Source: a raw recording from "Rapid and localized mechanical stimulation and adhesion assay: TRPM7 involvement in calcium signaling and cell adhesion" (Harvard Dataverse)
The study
The authors vibrate the gel beside cultured human umbilical vein endothelial cells (HUVECs) with a glass probe and measure intracellular calcium. One series varies the gel coating; another compares TRPM7 siRNA with non-targeting siRNA.

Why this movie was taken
It is one of many single-field recordings, made to compare calcium across conditions. This one is from the coating series: full fibronectin on a crosslinker-activated 20 kPa polyacrylamide gel, no siRNA, 37 °C. Left: DIC. Right: same field, YPet/ECFP ratio of the Cameleon calcium sensor (higher = more calcium; blue <=1.5, cyan 2.0, green 2.7, yellow 3.7, red >=5). Brightness follows sensor fluorescence; colour in dim areas is unreliable. 40x widefield; scale about 0.4 µm per pixel, inferred. 18 unevenly spaced frames at 0, 30, 60, 90, 120, 150, 237, 243, 253, 263, 273, 283, 293, 303, 313, 323, 353 and 383 s. The stimulus (about 207 Hz, probe set about 6 µm from the cell edge, then lifted) fell in the imaging pause between frames 6 and 7; it is not filmed and the probe position is not logged. Fluorescence was smoothed and background-subtracted; no bleach or drift correction.

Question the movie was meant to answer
Does the calcium ratio in the cell differ before and after the vibration, and if so where, by how much and for how long?

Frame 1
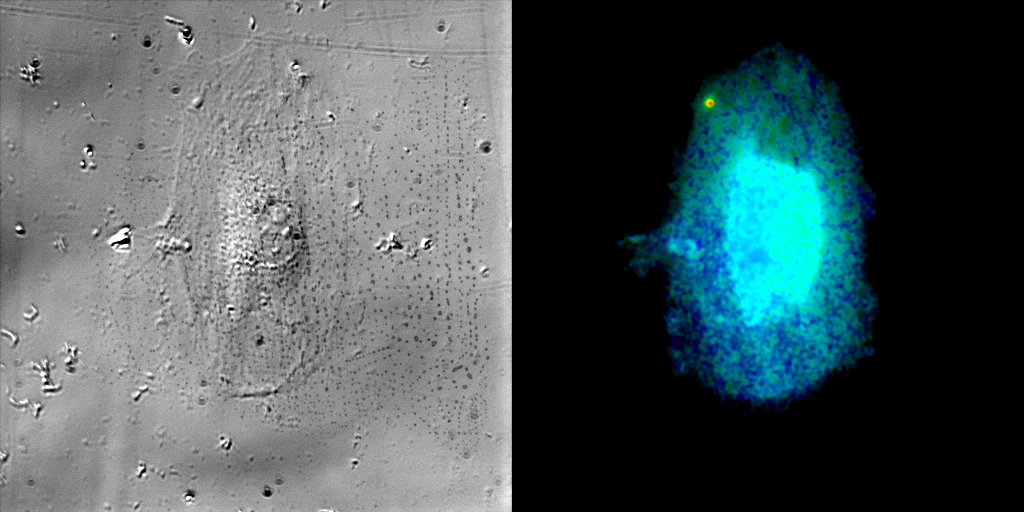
A single endothelial cell (HUVEC), with no labelled neighbour touching it, is at rest with low cytosolic calcium. It is spread widely over the gel: DIC shows a thick centre, where a nucleus with nucleolus-like bodies lies beside granular, organelle-rich cytoplasm, and a thin surrounding lamella with faint lengthwise lines that are probably stress fibres or ridges. Integrins should grip the fibronectin and couple the gel to the actin cytoskeleton.

In endothelial cells generally, pumps in the plasma membrane and ER keep cytosolic calcium near 100 nM. Opening of stretch-sensitive channels (TRPM7 is this study's candidate) or of IP3 receptors on the ER can raise it within seconds, and the pumps then clear it. The vibration will test whether gel deformation passed through these adhesions triggers such a rise.

Cameleon reads near 2.0 across the thick centre, with no wave or local hotspot inside it. The centre is brighter because more sensor lies in its depth; its nuclear side reads marginally higher than the granular side, too little to call a calcium gradient. The mottled lamella is too dim to interpret finely. The tiny high-ratio point at the margin is probably a fluorescent particle, since a calcium microdomain would rarely be so sharp; later frames can test this by its persistence.

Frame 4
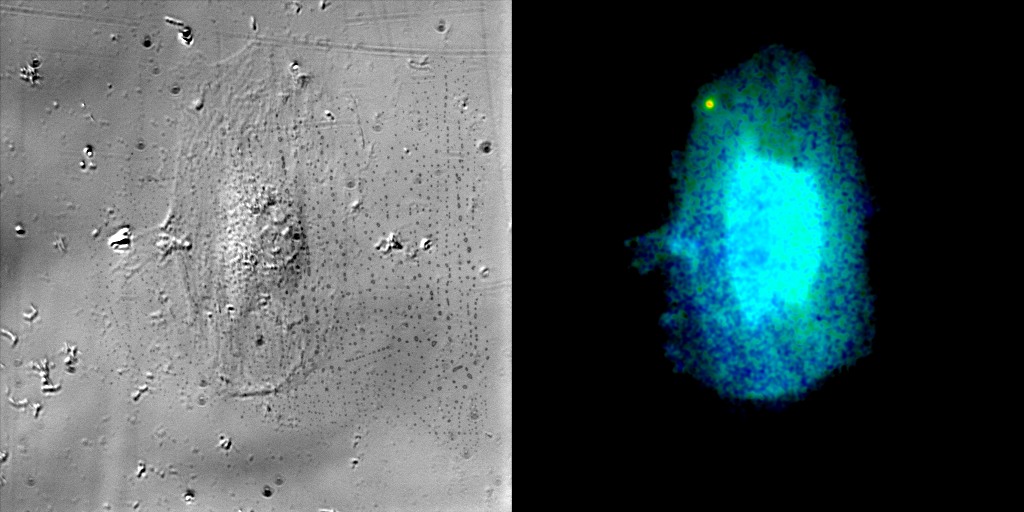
The cell holds its resting calcium steady before the stimulus, leak and pump fluxes presumably in balance. Across these four frames (this one is the fourth, so about 90 s by the acquisition schedule), Cameleon stays near 2.0 in the thick centre, with no spreading wave or sustained rise; spikes shorter than the 30 s sampling gap could be missed. The lamella's mottling changes from frame to frame without a trend, as expected of noise where sensor is scarce.

Body and nucleus keep their shape and place in DIC once whole-field drift is allowed for, so most of the cell stays firmly attached. The short side process is the exception: its sensor-filled tip draws in by roughly 2 µm, and fine lines fan out from it in DIC, probably retraction fibres left where it still grips the gel. Local adhesions there are probably yielding to actomyosin tension while calcium is at rest.

The nuclear side remains marginally higher in every frame. So fixed an offset is more probably optical, for instance organelle autofluorescence lowering the ratio on the granular side, than a calcium gradient. The marginal point persists with a slightly lower core and moves by less than 1 µm. Single calcium puffs last only tens of milliseconds (PMC9996433), so this supports a particle, though a ruptured or sensor-filled vesicle is not excluded.

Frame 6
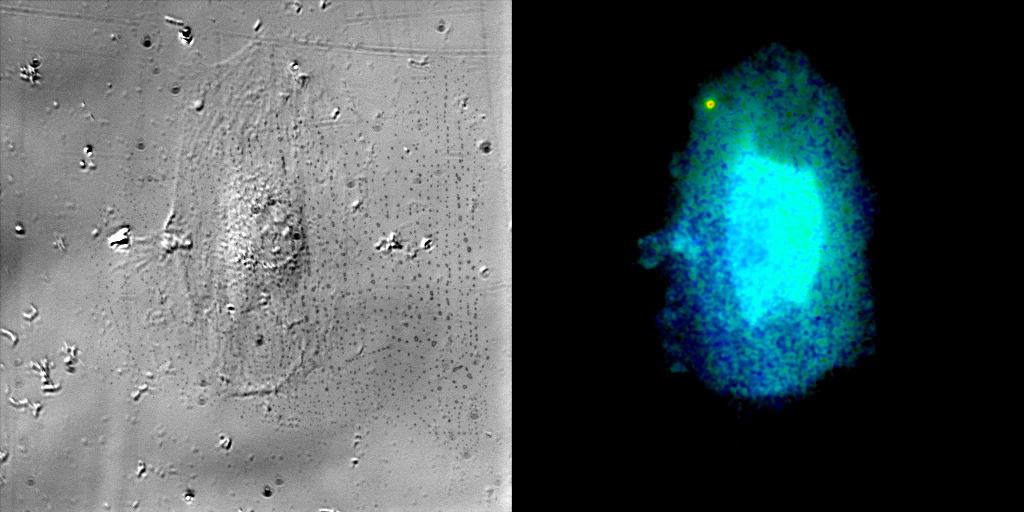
The cell is still at resting calcium in the last frame before the vibration (the sixth, 150 s on the acquisition schedule), so influx, ER release and pumping probably remain balanced. Cameleon stays near 2.0 across the thick centre. The lamella toward the far pole read about 3% higher one frame ago and has fallen back, a fluctuation too small to call a calcium transient, and the nuclear-to-granular offset persists. The lack of a steady drift over 150 s also suggests that uneven bleaching of the two fluorophores has been minor, making this a usable baseline.

The side process keeps retracting. Its sensor-filled tip has drawn in by about 2 µm since 90 s and roughly 4 µm since the start, and DIC matches this: the ruffled process condenses into a more compact knob with fine lines, probably retraction fibres, fanning out from it. This slow retraction, near 2 µm per minute, runs at resting calcium, so it began without the stimulus; weakening adhesions under steady actomyosin tension would explain it. The body and nucleus hold still. The marginal point persists, with under 1 µm of net movement and a core that varies both ways, still favouring a particle or vesicle over calcium signalling.

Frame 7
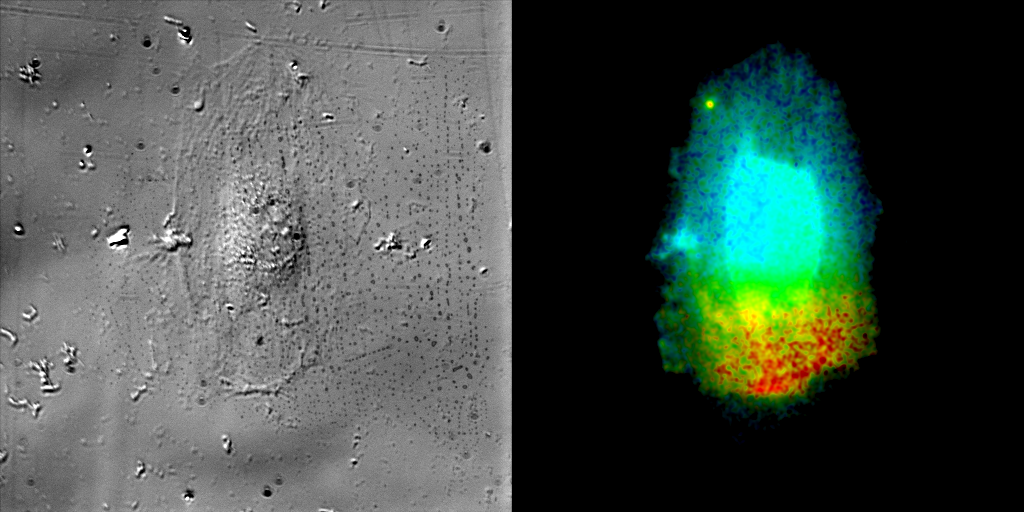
The cell has raised its calcium at one end, the lamella pole opposite the marginal bright point, in this first frame after the vibration (237 s on the acquisition schedule). Cameleon there jumps from about 1.9 to roughly 3.5–4.6, highest near the outer margin, and grades down through about 2.7 where it meets the thick centre. The base of the side process rises less, from about 1.85 to 2.4; the nuclear part of the centre and the far pole stay within about 2% of baseline. The rise is coherent, far exceeds earlier mottling and reaches into the well-labelled centre, so noise or bleaching is unlikely.

Calcium probably entered or was released at this pole, perhaps through stretch-gated channels nearest the probe, whose position is unlogged. In earlier work with a similar device, HUVEC responses needed external calcium, and blocking ER release left mostly local rises near the probe (PMC3203865). The margin-to-centre slope could be a wave caught advancing or sustained local influx balanced by pumps and buffers; one frame cannot separate these.

The side process has meanwhile pulled in by about another 4 µm across the 87 s pause, and DIC shows it as a compact knob with radiating fibres. It was already retracting, so calcium cannot have started this, but raised calcium at its base could have strengthened contraction. Body and nucleus stay in place, arguing against major damage, though a small membrane leak is not excluded.

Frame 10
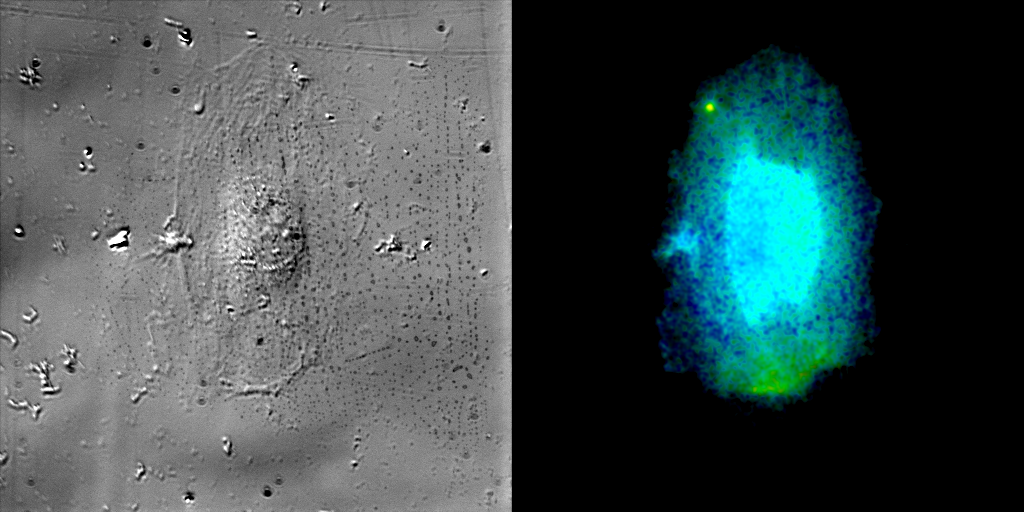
The cell is clearing the calcium from the stimulated pole. On the acquisition schedule the interval is 26 s (237 to 263 s). Cameleon there falls only modestly in the first 6 s, drops steeply over the next 10 s, and ends near 2.7 in a small patch at the outer margin. The raised zone withdraws from the thick centre toward that margin, and the far pole never rises. This weakens my earlier idea of a wave caught advancing and fits a local source at the margin that is weakening or has stopped. Even clearance of a gradient highest at the margin would look much the same, and a wave that ended during the imaging pause cannot be excluded.

Plasma-membrane and ER pumps, with buffering and diffusion, probably remove the excess. The residual patch could be lingering influx or simply where calcium peaked. The side process, its base back near resting calcium by 253 s, goes on retracting by about 2 µm, so the contraction outlasts the local calcium rise. Recovery with body and nucleus unmoved argues against an open membrane tear, but not a small one that resealed. The marginal point barely responds in ratio, again favouring a particle or vesicle.

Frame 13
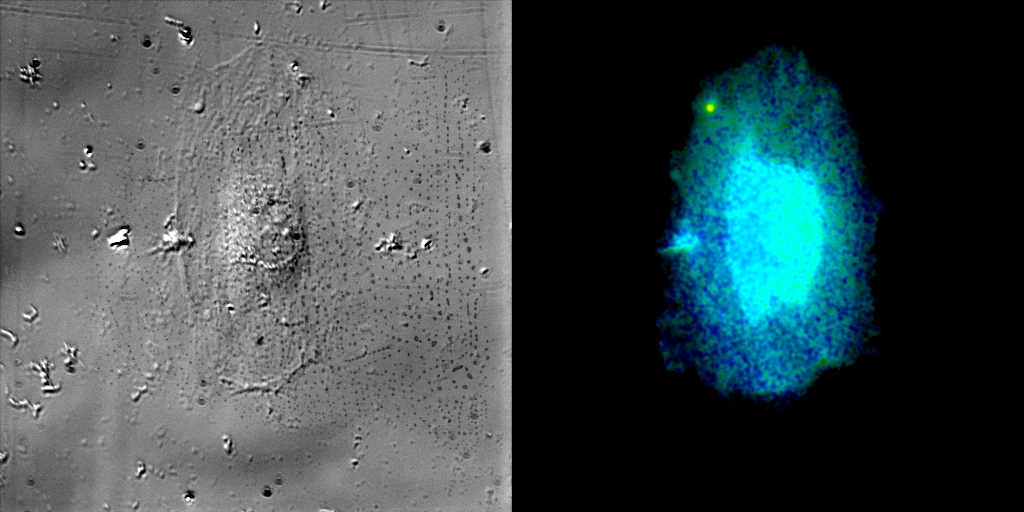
The cell returns its stimulated pole close to resting calcium, but not smoothly. On the acquisition schedule (263 to 293 s), Cameleon at the outer margin fades from about 2.7 to roughly 2.3 in the first 10 s. It then rises again to about 2.6 in a patch on the nuclear-side flank of the pole, while the middle of the margin goes on falling, and by the last frame the pole is at about 2 or below, leaving only a speck near 2.1 at that flank. The rebound appears in one frame of dim lamella, but it is coherent and several times the baseline fluctuation.

Simple pumping and diffusion would give a steady decline, so the rebound suggests a brief second pulse, perhaps channels reopening or a small IP3-receptor release. The source therefore had probably not fully stopped at 263 s. The thick centre and far pole stay near baseline, so the pulse remained local, and the main response lasted under about a minute after imaging resumed.

The side process, already back at resting calcium, still retracts by about 2 µm and rounds up in DIC, with fewer radiating fibres. Its contraction therefore no longer tracks bulk calcium there; body and nucleus hold still.

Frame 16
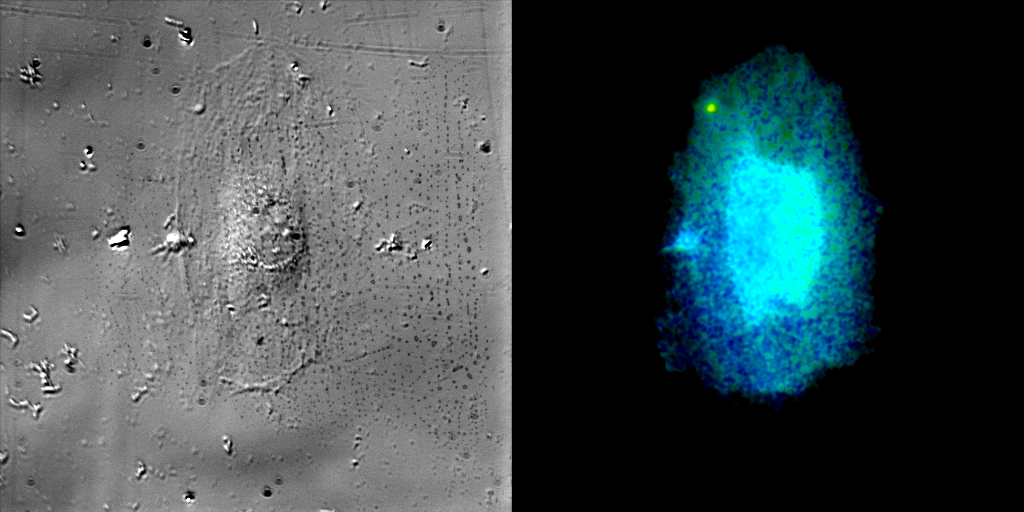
The cell has settled back to resting calcium and stays there, so pumping and leak are probably in balance again at the stimulated pole. On the acquisition schedule (293 to 323 s), the last raised speck on that pole's nuclear-side flank is gone within the first 10 s. Cameleon there then stays near 2 or below, within the usual lamella mottling, and no further pulse appears in frames 10 s apart. The earlier rebound therefore looks like a single late event rather than the start of repetitive oscillations, although shorter spikes could be missed.

The thick centre remains near 2.0 with its fixed nuclear-to-granular offset, and the far pole is unchanged. No delayed calcium spread is seen. Body and nucleus hold still in DIC, so quiet calcium and a stable cell body together argue further against a lasting membrane leak.

The side process is now nearly finished retracting: its tip moves in by only about 1 µm and DIC shows a rounded, thick knob against the lamella edge. Most of the thin, sensor-bearing sheet that once extended beyond that edge has been drawn in, probably by actomyosin contraction after its adhesions gave way.

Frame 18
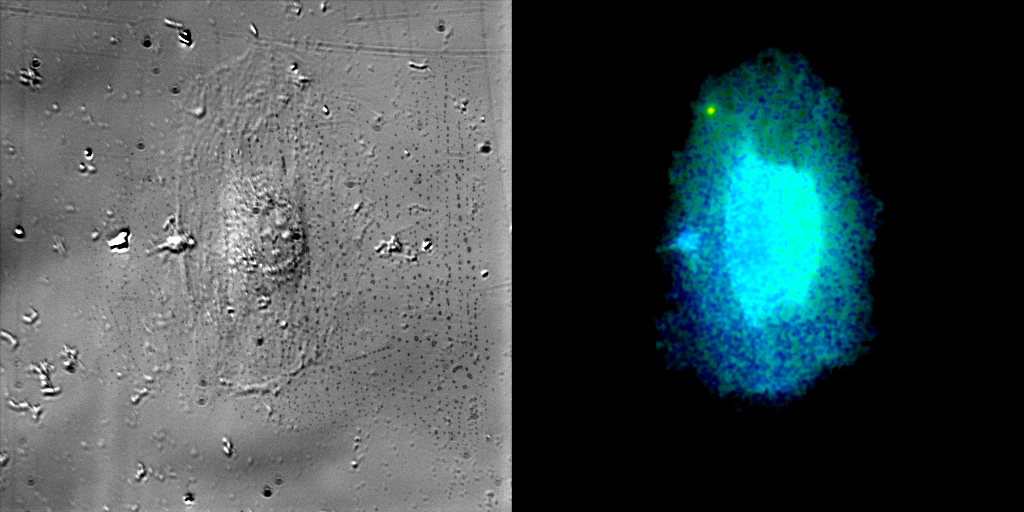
The cell ends the recording at resting calcium, with no visible new response over the last 60 s of the acquisition schedule (323 to 383 s). Cameleon stays near 2.0 in the thick centre, and the stimulated pole keeps only its usual low mottling, so pumping and leak are probably balanced again. Sampling has slowed to 30 s, so a pulse as short as the earlier rebound could now be missed. The nuclear-side offset persists, still more probably optical than a calcium gradient. The side process no longer shortens measurably and remains a compact knob. Body and nucleus keep their shape and place in DIC, again arguing against lasting damage.

Across the movie, the cell therefore shows a local, reversible rise at one pole, from about 1.9 to roughly 3.5–4.6 in dim lamella, mostly gone within a minute of imaging resuming. Its true onset and peak fell in the pause. Alongside it the side process retracted by about 12 µm, starting before the stimulus and moving faster across and after it. Stretch-gated entry fits the calcium pattern, but one cell without blockers or a sham control cannot separate it from store release or a resealed membrane leak, nor implicate TRPM7.

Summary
An endothelial cell keeps cytosolic calcium low by balancing leak against pumps in the plasma membrane and ER. Its adhesions can pass gel deformation to the cytoskeleton and to stretch-sensitive channels. Times here follow the acquisition schedule. From 0 to 150 s this HUVEC rested, with Cameleon near 2.0 in the thick centre, while a short side process slowly retracted. At 237 s, after the unfilmed vibration, one lamella pole read roughly 3.5–4.6, highest at its outer margin and grading down into the centre. By 263 s the rise had shrunk to a marginal patch near 2.7, as pumping, buffering and diffusion probably outpaced the weakening source. The patch dimmed at 273 s, rebounded to about 2.6 on one flank at 283 s, and was down to a speck at 293 s and gone by 303 s. The cell then stayed at rest to 383 s. The side process retracted faster across the pause and until about 300 s, then stopped. Body and nucleus held still in DIC, arguing against gross damage. Entry through stretch-gated channels near the probe fits, but store release or a resealed leak is not excluded.

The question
Partly answered. Calcium does differ after the vibration: averaged over the third of the cell at the pole opposite the bright point, the ratio rose from about 1.9 (0–150 s) to 3.5 at 237 s, with a local peak near 4.6, imprecise because the lamella is dim. The middle third rose by under 10% and the far third by at most about 2%. In an earlier study of similar vibration, responses confined near the probe made up about 20% of control HUVECs (PMC3203865), and this cell fits that local type. Frames at 243–263 s show decay, 283 s a rebound, and 303–383 s recovery. The rise lasted at least 46 s as a patch (237–283 s), with a last speck at 293 s, and at most about 153 s (150–303 s), since its onset and true peak fell in the pause. Four other cells of this dataset, on three coatings, were also flat before the pause and raised in the first frame after it, so the procedure in the pause probably is the trigger. With no sham control or logged probe position, this cannot separate vibration from probe placement.

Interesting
First, the pole's calcium rebounded at 283 s on its nuclear-side flank while the rest of the margin kept falling. Channels may have reopened or IP3 receptors fired briefly. Confidence is moderate, as only one dim frame shows it, though well above baseline fluctuation. Faster imaging with calcium-free medium or an IP3-receptor blocker would separate these.

Second, the side process retracted by about 12 µm in both sensor and DIC views: about 4 µm in the 150 s before the pause, 4 µm across it, and 4 µm in the next minute. The pull speeded up from roughly 2 to 4 µm per minute around the stimulus, when calcium at its base rose briefly by about a quarter, and stopped near 300 s. Confidence is high for retraction and low for a calcium cause, since it began at rest. A myosin light-chain kinase inhibitor and unstimulated controls would test it.

Third, the bright marginal point moved nearly 2 µm toward the cell centre relative to the gel, mostly after the pause, and its ratio fell. A refractile body at the lamella edge moves with it in DIC, so it may be a particle or vesicle carried by retrograde actin flow or by a local pull on the edge. Confidence is moderate for movement, low for mechanism. Actin labelling, blebbistatin and single-channel images would test this.

